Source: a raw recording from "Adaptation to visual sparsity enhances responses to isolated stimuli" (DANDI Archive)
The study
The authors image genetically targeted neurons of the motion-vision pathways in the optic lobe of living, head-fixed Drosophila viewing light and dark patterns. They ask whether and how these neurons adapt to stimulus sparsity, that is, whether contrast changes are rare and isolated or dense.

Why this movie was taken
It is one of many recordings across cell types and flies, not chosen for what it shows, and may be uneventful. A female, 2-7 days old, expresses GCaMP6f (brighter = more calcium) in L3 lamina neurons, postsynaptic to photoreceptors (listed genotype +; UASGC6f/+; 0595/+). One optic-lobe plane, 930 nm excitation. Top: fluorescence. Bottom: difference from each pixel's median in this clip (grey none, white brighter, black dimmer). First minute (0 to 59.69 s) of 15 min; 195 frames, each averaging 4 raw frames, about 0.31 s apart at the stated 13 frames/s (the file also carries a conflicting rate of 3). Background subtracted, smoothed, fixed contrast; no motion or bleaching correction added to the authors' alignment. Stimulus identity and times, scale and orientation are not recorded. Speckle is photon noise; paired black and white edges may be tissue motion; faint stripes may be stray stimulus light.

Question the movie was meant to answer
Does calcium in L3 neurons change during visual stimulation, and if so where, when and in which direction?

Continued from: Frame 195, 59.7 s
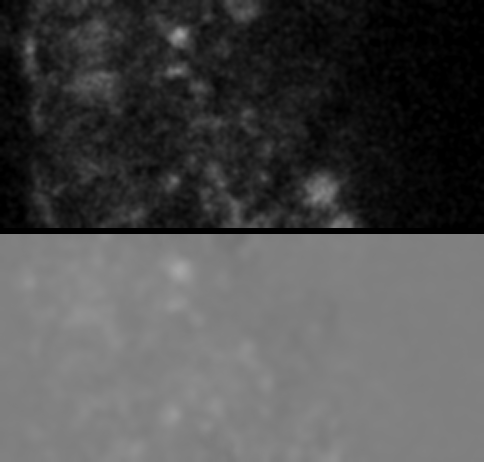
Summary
L3 neurons tell the medulla how dark each point of the scene is. In other work, light makes photoreceptors release histamine, which hyperpolarizes L3; dimming removes that inhibition, and calcium enters its terminals [PMC8967382]. The beaded row here is probably those terminals, one per column.

The terminals loaded within 0.6 s and stayed high to 4 s. They then emptied and reloaded on a regular two-second beat until about 17 s, in opposite phase to stray screen light. With stray light low they held calcium from 17.8 to 21.2 s, then emptied when striped stray light appeared at 21.2 s and stayed low while it lasted, to about 57.5 s. Four pulses of about a second interrupted this lit period. Those at 27.4-28.6 s and 55.4-56.0 s travelled from upper to lower terminals, and those at 38.8-39.7 s and 47.7-48.3 s from lower to upper. When the stripes vanished at 57.8 s, the whole row rose together. The large round profile faded by about 30 percent in the first several seconds, then stayed nearly steady and never followed the cycles, so the swings are calcium. Tissue shifts clearly affect only 35.1-35.4 s and 39.7-40.0 s.

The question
Yes. Calcium in the presumed L3 terminals rises when the screen is dark and falls when it is lit. The stimulus log is missing, but stray screen light gives the timing of large luminance changes: each flicker fall follows a rise in stray light by about 0.3 s, the long low period begins with the stripes at 21.2 s, and the last rise coincides with their loss at 57.8 s. Five companion recordings share this light sequence. Two other L3 flies respond with the same sign, whereas ON-pathway L5 and Mi1 follow the flicker with the opposite sign.

Whole-screen changes act along the entire row. The four pulses run along it, and stray light does not fall fully to its dark level during them, so they probably mark moving dark bars or edges. The movie does not show those directly. That histamine mediates the responses is known physiology, not seen here. Adaptation to sparsity cannot be judged.

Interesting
1. Calcium pulses pass along neighbouring terminals in about 0.3 to 0.4 s and reverse direction: down, up, up, down. The same order occurs in two other L3 flies, so it is very likely set by the stimulus as retinotopic readout of motion. Confidence is high for the sequence, moderate for a dark bar as cause. Bars in known directions and single-column flashes would settle it.

2. In the lit period the row's resting level sinks by about a quarter to a third between 23 and 41 s, then changes little; after each later pulse it returns to its previous floor rather than undershooting. Residual calcium clearance under steady inhibition or slow focus drift could explain it. Confidence in the decline is moderate, in its cause low. A calcium-insensitive red marker would separate them.

3. The columns hold calcium differently in the dark. From 17.8 to 20.9 s the two uppermost strong beads lose less than a fifth of their signal above median, the lower strong beads about 30 percent and the lower terminals more. Columns may differ in luminance or in decay kinetics. Confidence is moderate for the difference, low for its cause. Full-field steps plus receptive-field mapping would distinguish these.

4. Two broad profiles beside the row follow the flicker and brighten with or just before its upper end in all four pulses. They are probably other L3 compartments rather than focus artefacts. Confidence is moderate; a z-stack would identify them.

